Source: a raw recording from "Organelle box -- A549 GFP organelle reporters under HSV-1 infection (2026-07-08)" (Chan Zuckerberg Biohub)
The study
Live A549 human lung adenocarcinoma cells, each well carrying one GFP-tagged organelle marker, are left uninfected or given mCherry-tagged herpes simplex virus 1 (HSV-1) at MOI 3 and imaged on a spinning-disk confocal.

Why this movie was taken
It is one of 32 infected fields (wells B2, C2) filmed with this marker, alongside 18 uninfected fields (A2, D2), in an organelle imaging collection. It was not chosen for its content and may be uneventful. Top left: GFP-TOMM20, mitochondrial outer membrane. Top right: label-free phase reconstructed from brightfield, one plane. Bottom left: the virus's mCherry, which fills infected cells, one plane. Bottom right: Hoechst (DNA), one plane. Seven frames, at 0, 3, 6, 9, 12, 15 and 18 h after virus addition; 0.351 µm per pixel. GFP is a maximum projection that may not span the cells' whole depth; the other panels can miss out-of-plane structures. Fluorescence is reduced in size, with gamma 0.7 and fixed contrast; the brightest parts can saturate. Bleaching, drift and focus are uncorrected. Cells can move, divide or detach unseen between frames, and fields of one well may overlap.

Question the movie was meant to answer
What, if anything, happens to the mitochondrial marker, cell shape, viral mCherry and nuclei over 18 h after virus addition, and how does this compare with uninfected fields?

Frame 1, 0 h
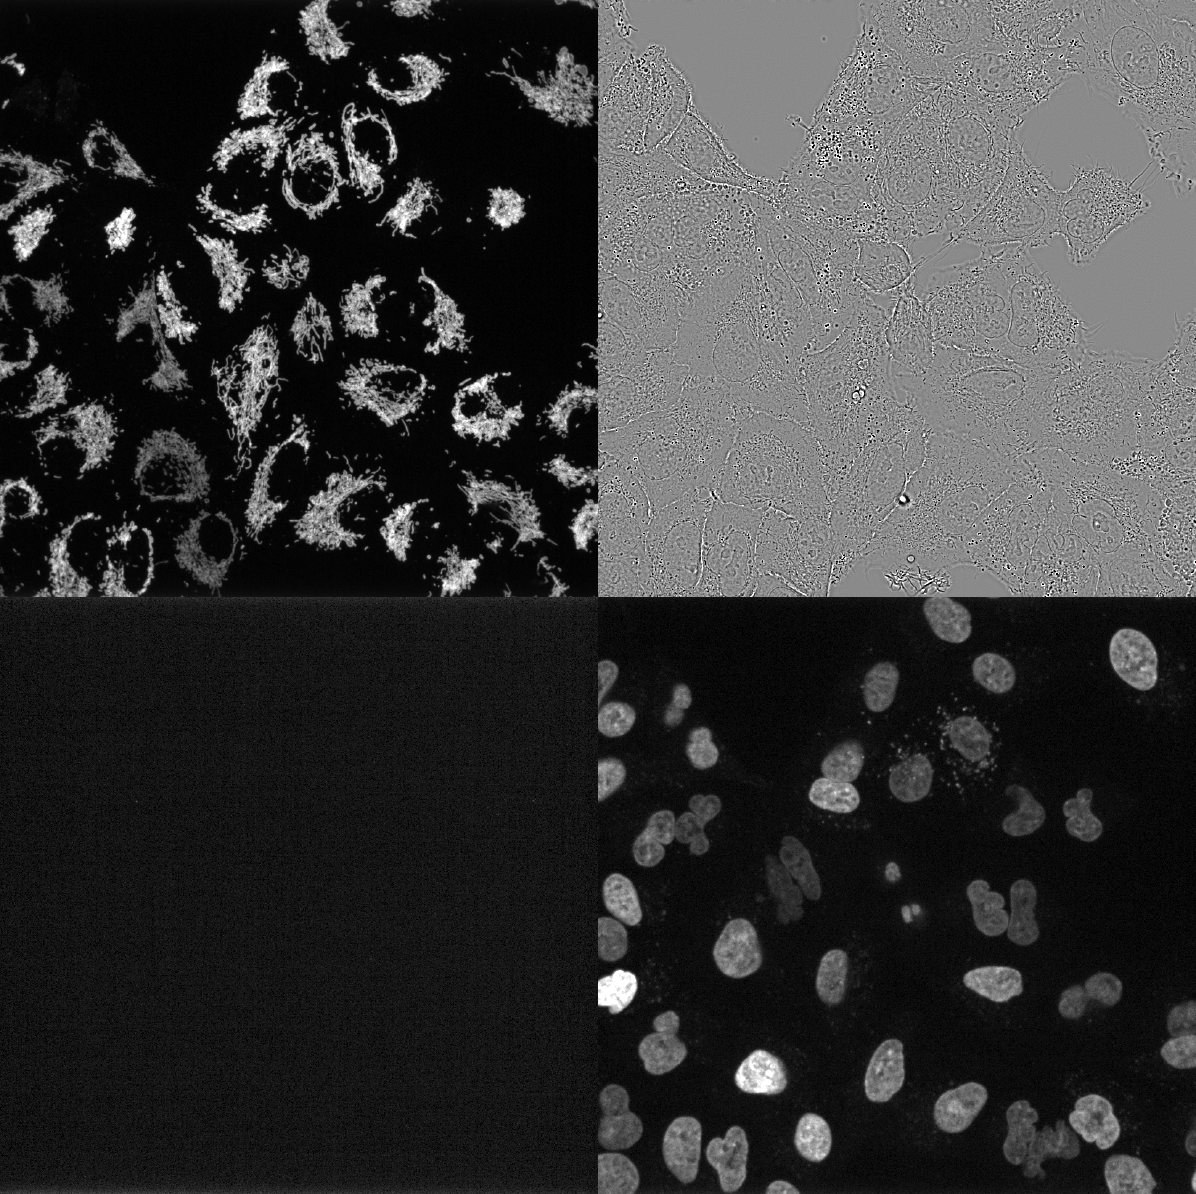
These A549 cells form a spread, nearly confluent epithelial sheet with a few bare gaps, and they are about to meet HSV-1. TOMM20 sits in the outer mitochondrial membrane as part of the import machinery, so its GFP tag outlines the organelles. Mitochondria normally fuse, divide and ride along microtubules, supplying ATP and helping control innate immune signalling and apoptosis. HSV-1 delivers its genome to the nucleus, where it is transcribed and copied and capsids assemble. The experiment asks whether this takeover reshapes mitochondria, nuclei and cell form.

At 0 h the cells show no sign of viral expression: mCherry is at background, as expected before viral genes have been read, so this cannot show which cells have taken up virus. Mitochondria are mostly threads and short tubules packed around nuclei, often massed on one side, with some shorter fragments; dimmer cells probably express less tagged TOMM20. Cells lie flat with granular cytoplasm and visible boundaries.

Many nuclei are smooth ovals with textured chromatin, but a good number are already lobed or dumbbell-shaped, and a few small DNA bodies lie between them. These irregularities precede any visible viral expression, so later ones cannot automatically be blamed on HSV-1. Hoechst specks surround two nuclei; their identity is uncertain, possibly dye in vesicles or cytoplasmic DNA.

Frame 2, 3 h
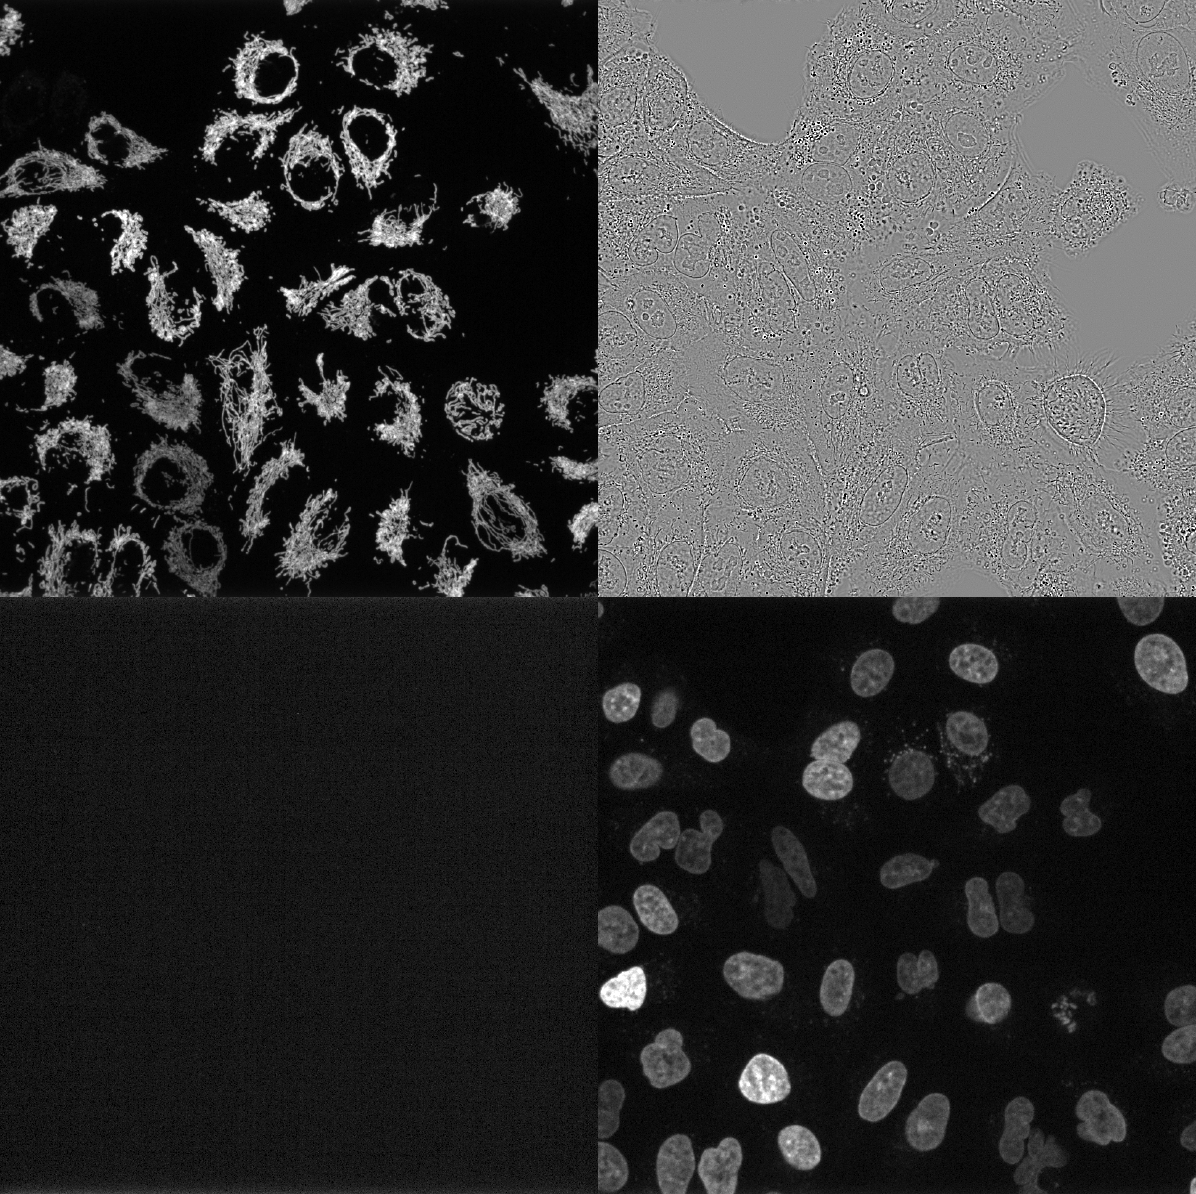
The sheet is still behaving like a growing epithelium: viral mCherry remains at background, so reporter expression is not yet detectable, though early viral gene activity could be under way. One cell toward the right has entered mitosis. It has rounded up, leaving retraction fibres attached to the substrate, while its DNA has condensed into separate clumps without a smooth nuclear outline, which fits prometaphase. Its mitochondria, earlier gathered beside the nucleus, are now dispersed as threads through the rounded cell, which would help share them between daughters.

Two of the small DNA bodies noted at 0 h were probably compact daughter nuclei finishing a division; larger nuclei, one lobed, now lie nearby.

In several interphase cells the mitochondria form longer, better-separated threads, so the share of the network in small fragments has dipped slightly, from about 21 to 17%. Uninfected fields do not lengthen over these hours, and focus has barely changed, so this is probably real and could be an early response to exposure to virus, through more fusion or less fission, although no cell yet proves itself infected. Cells bordering the upper gap have advanced into it, as cells in uninfected sheets also do.

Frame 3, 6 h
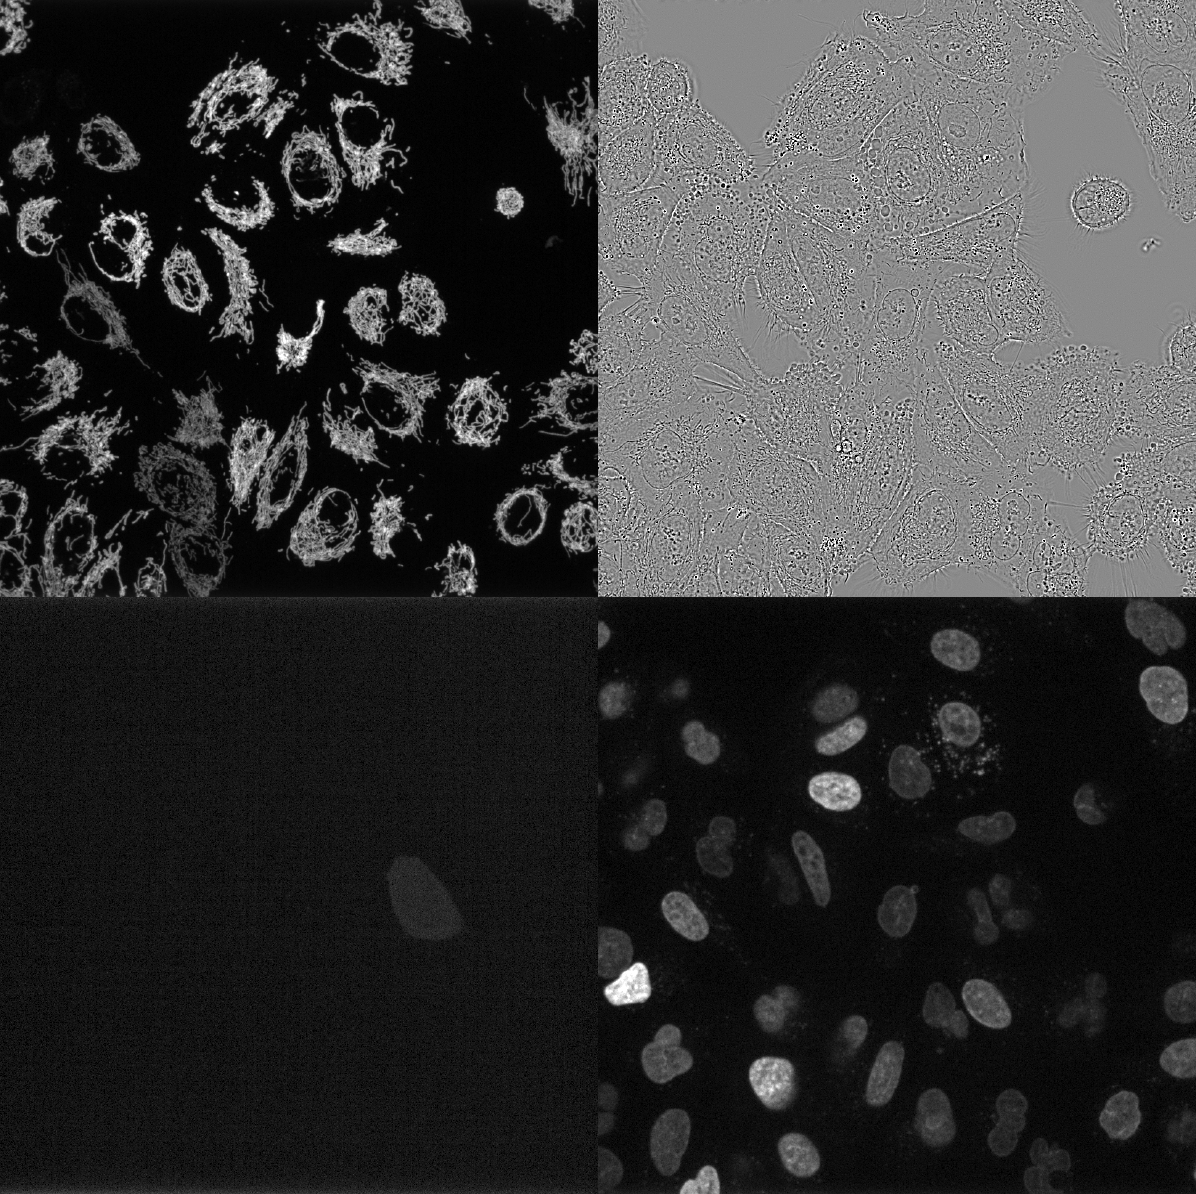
Viral gene expression has become detectable in one cell of this field: mCherry fills a compact cell bordering the right-hand gap, one of a neighbouring pair. Its mitochondria remain a looping network of threads, much like those of mCherry-negative cells, so reporter expression has begun here without obvious fragmentation. Its nucleus looks faint and lobed, but blur as the cell contracts could explain much of that. Negative cells may still be infected, with reporter below detection.

Across the field, mitochondria have grown more threadlike still, with only about 14% of the network in small fragments against about 25% in uninfected fields. Fusion probably outpaces fission here; elongated, branched mitochondria have been described in HSV-1 infection of other cells [PMC9262197].

The sheet has begun to loosen. Several cells have drawn in, leaving retraction fibres and small new gaps, and the isolated cell has rounded up with its mitochondria in a ball, but cells still cover about 85% of the area. Uninfected sheets spread and close their gaps over these hours, so early viral remodelling of adhesion and cytoskeleton is likelier than ordinary migration, although single cells could be entering mitosis.

Where the prometaphase cell stood, one flatter cell now holds a dim, multilobed nucleus ringed by mitochondria. With no clear daughter pair, it probably left mitosis without dividing properly, although the exit itself was not filmed.

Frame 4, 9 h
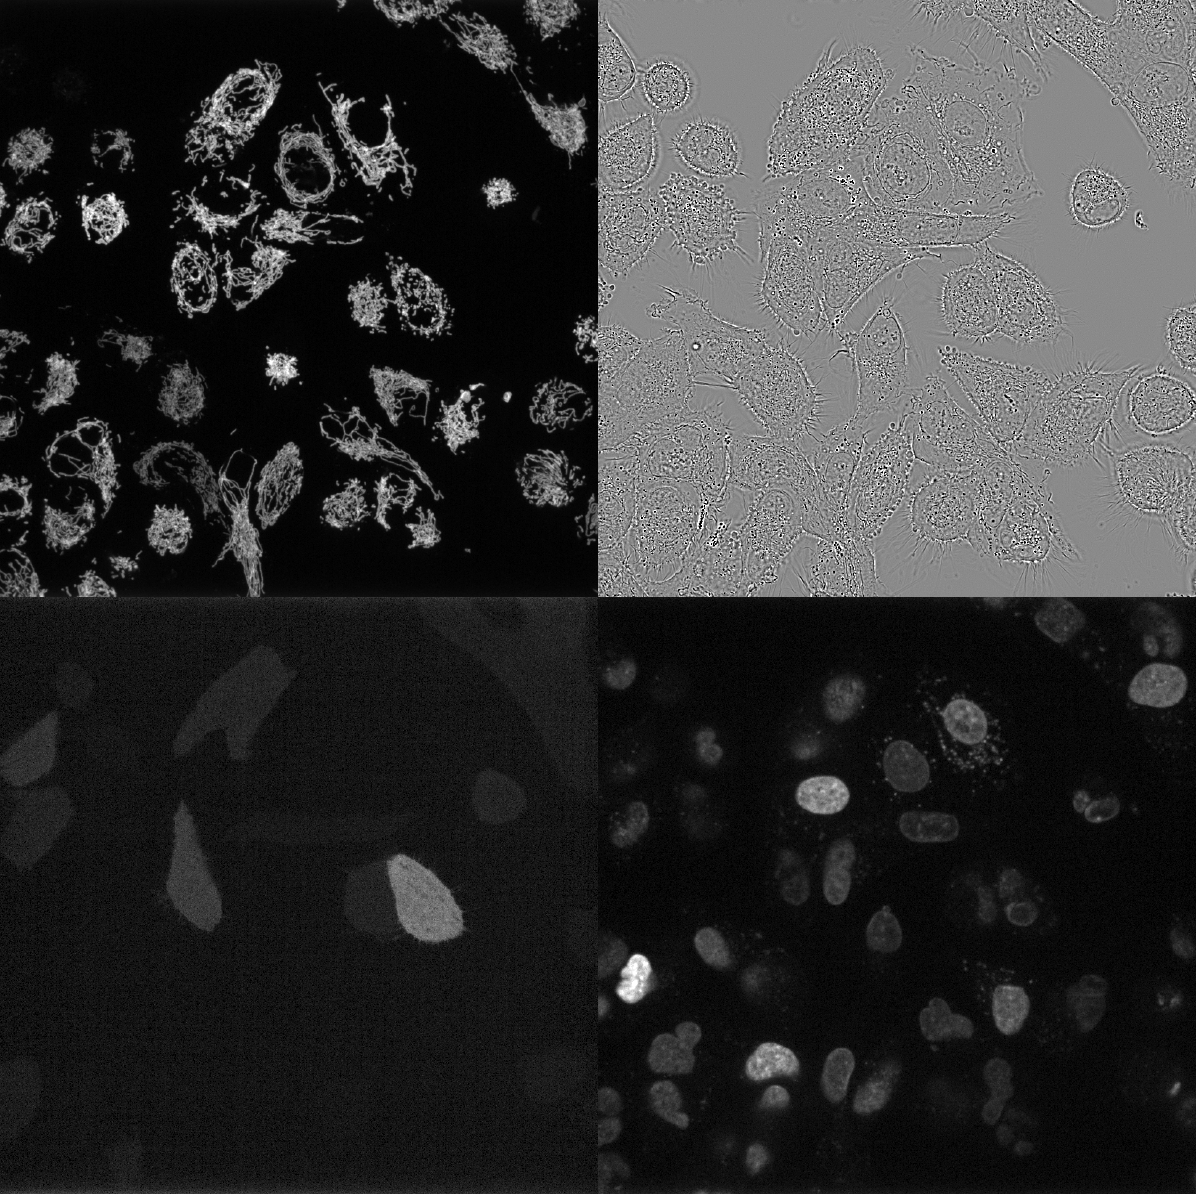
HSV-1 gene expression is now spreading through the field, unevenly: the first mCherry-positive cell has brightened strongly, its partner is faintly positive, and several other cells have crossed detection. The spread in brightness probably reflects differing viral doses and start times after the same inoculation, more than a second round of infection; even at higher MOI, reporter onset in another HSV-1 study differed by more than 3 h between cells [PMC5671993].

In the brightest cell, the looping mitochondrial network of 6 h has broken into short rods and dots around the nucleus. Increased fission or reduced fusion is likely, though this is one cell. Another clearly positive cell keeps many threads, and several cells without clear mCherry retain long ones, so fragmentation does not simply follow reporter onset. The bright cell's nucleus includes a rimmed, dim-centred body, possibly chromatin pushed outward by viral replication.

The sheet is now retracting clearly: cell cover has dropped from about 85 to 76%, while uninfected sheets keep filling in. Many contracted cells have little or no mCherry, so either retraction precedes detectable reporter or signals from neighbours contribute. Some rounding is probably mitotic, since two round cells near the right edge show only small condensed DNA clumps among dispersed mitochondrial threads, one mCherry-negative and one faintly positive. The isolated round cell is also faintly positive but has no condensed chromosomes, which weakens the earlier suggestion of mitotic entry.

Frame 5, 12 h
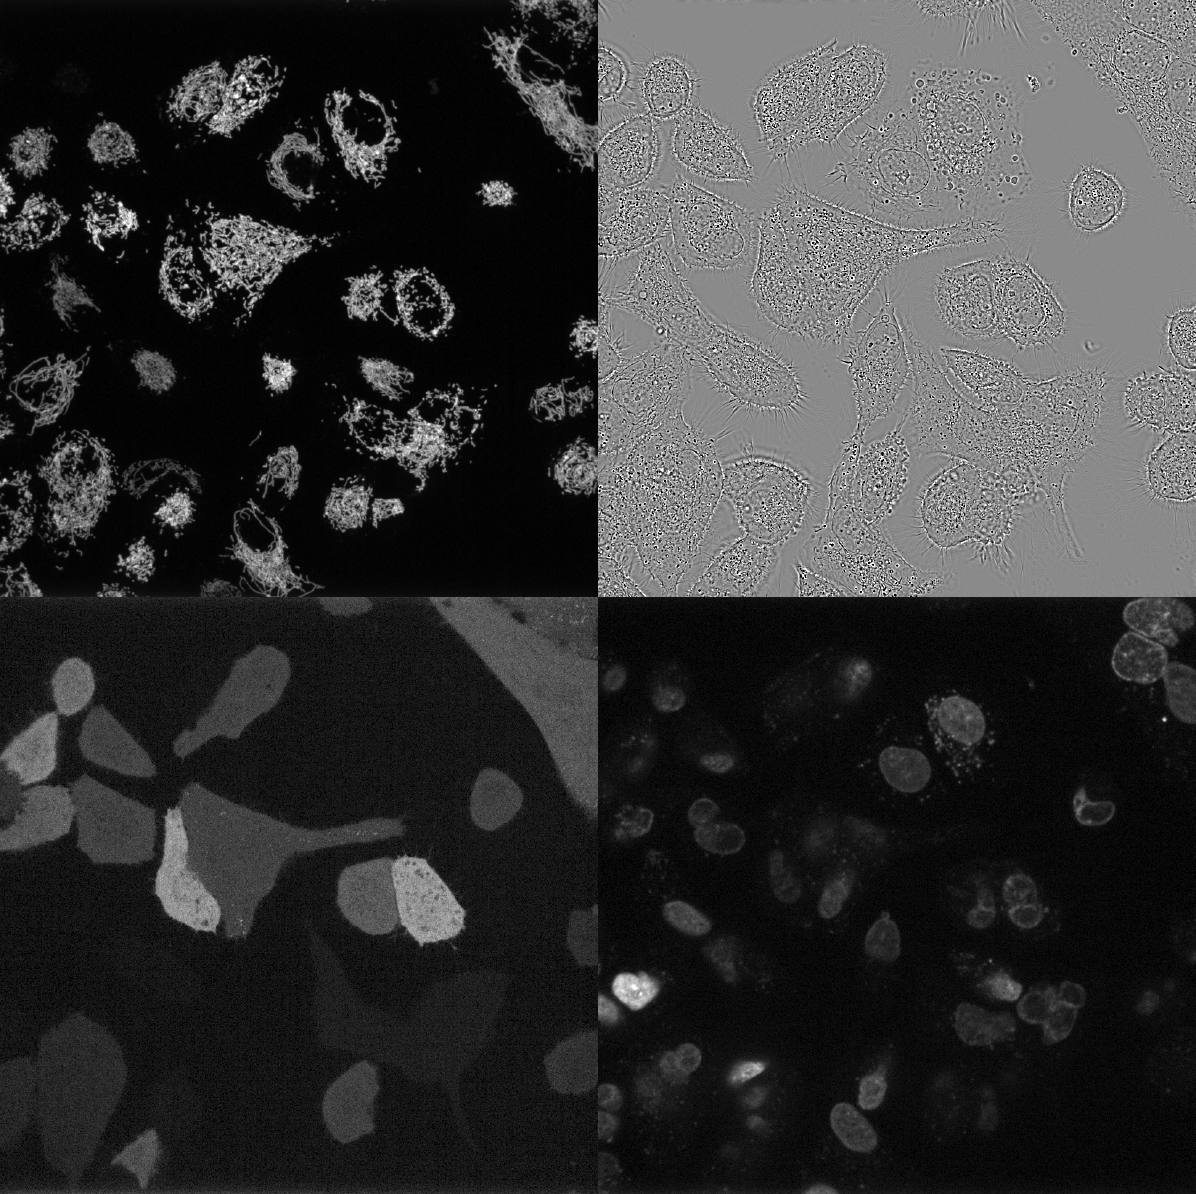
Infected cells now appear to be fusing. Beside one of the brightest cells, several separate cells have given way to one broad body with a long process, filled evenly by mCherry, holding several nuclei and sharing a spread of mitochondria. In the lower right, neighbouring cells now look like one sheet of dim mCherry with nuclei gathered together, and a broad, evenly dim body at lower left stands where two cells lay at 9 h. HSV-1 glycoproteins at the cell surface can drive such fusion, most readily in viruses with mutations that promote syncytia [PMC5962101], though overlap or spreading of single cells remains possible without seeing membranes open. The upper-right mass, with clustered nuclei, may be another syncytium, but nuclei also cluster in uninfected A549 sheets.

Viral expression has risen in most cells, and fusion could also share reporter between neighbours. In the lower-right mass, the long mitochondrial threads of 9 h have become short rods although its mCherry is barely detectable, while a cell without clear mCherry at the lower edge keeps threads. The upper-right positive mass keeps some too, so breakup does not follow reporter level strictly.

More nuclei are dim-centred with bright rims, unlike those in uninfected fields, which is consistent with replication compartments displacing chromatin. In the first positive cell, the small mCherry-excluding spaces, a few already faintly visible at 9 h, are now larger and more distinct, probably vacuoles.

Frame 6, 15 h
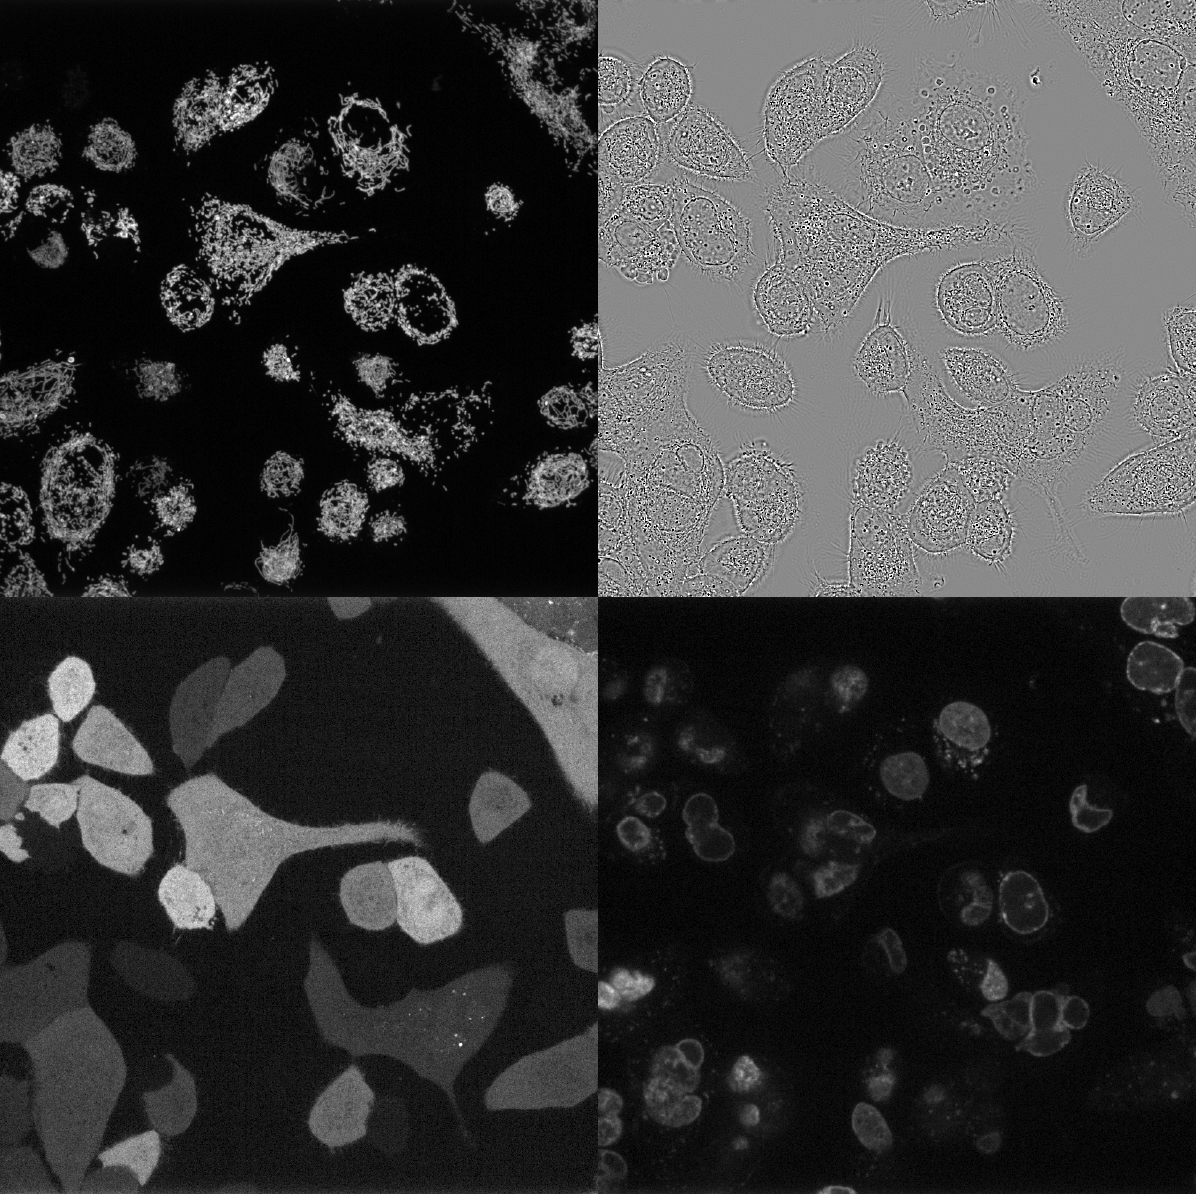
Viral gene expression is climbing through most of the field, and mitochondrial fragmentation is catching up with it. The broad body, dim at 12 h, is now about three times brighter in mCherry, and its mitochondria have gone from a meshwork to mostly short rods and dots. The upper-right mass, an exception at 12 h, has also lost most of its long threads, while the lower-right mass carries scattered dots. Small fragments now make up about 29% of the field's mitochondrial network, twice the 6 h share but only modestly above uninfected cells. A dimly positive cell at the left edge keeps threads, as do the two mCherry-negative cells with Hoechst specks. Breakup therefore often comes some hours after reporter onset, through more fission or less fusion, but its timing differs between cells.

The bright cell beside the broad body has rounded up behind a sharp mCherry boundary, so those two have not mixed cytoplasm. In the left-hand cluster, a blebbing cell is barely positive, and the lower-edge negative cell has also contracted, so rounding does not require strong reporter.

More nuclei show thin bright rims around dim interiors, including a large oval one in the first positive cell, and the isolated cell's DNA remains a crescent. The lower-left body now shows a packed group of rimmed nuclear lobes, which supports its being multinucleate. None of the uninfected nuclei at this age is hollowed like this, which strengthens the case for chromatin displaced by viral replication compartments.

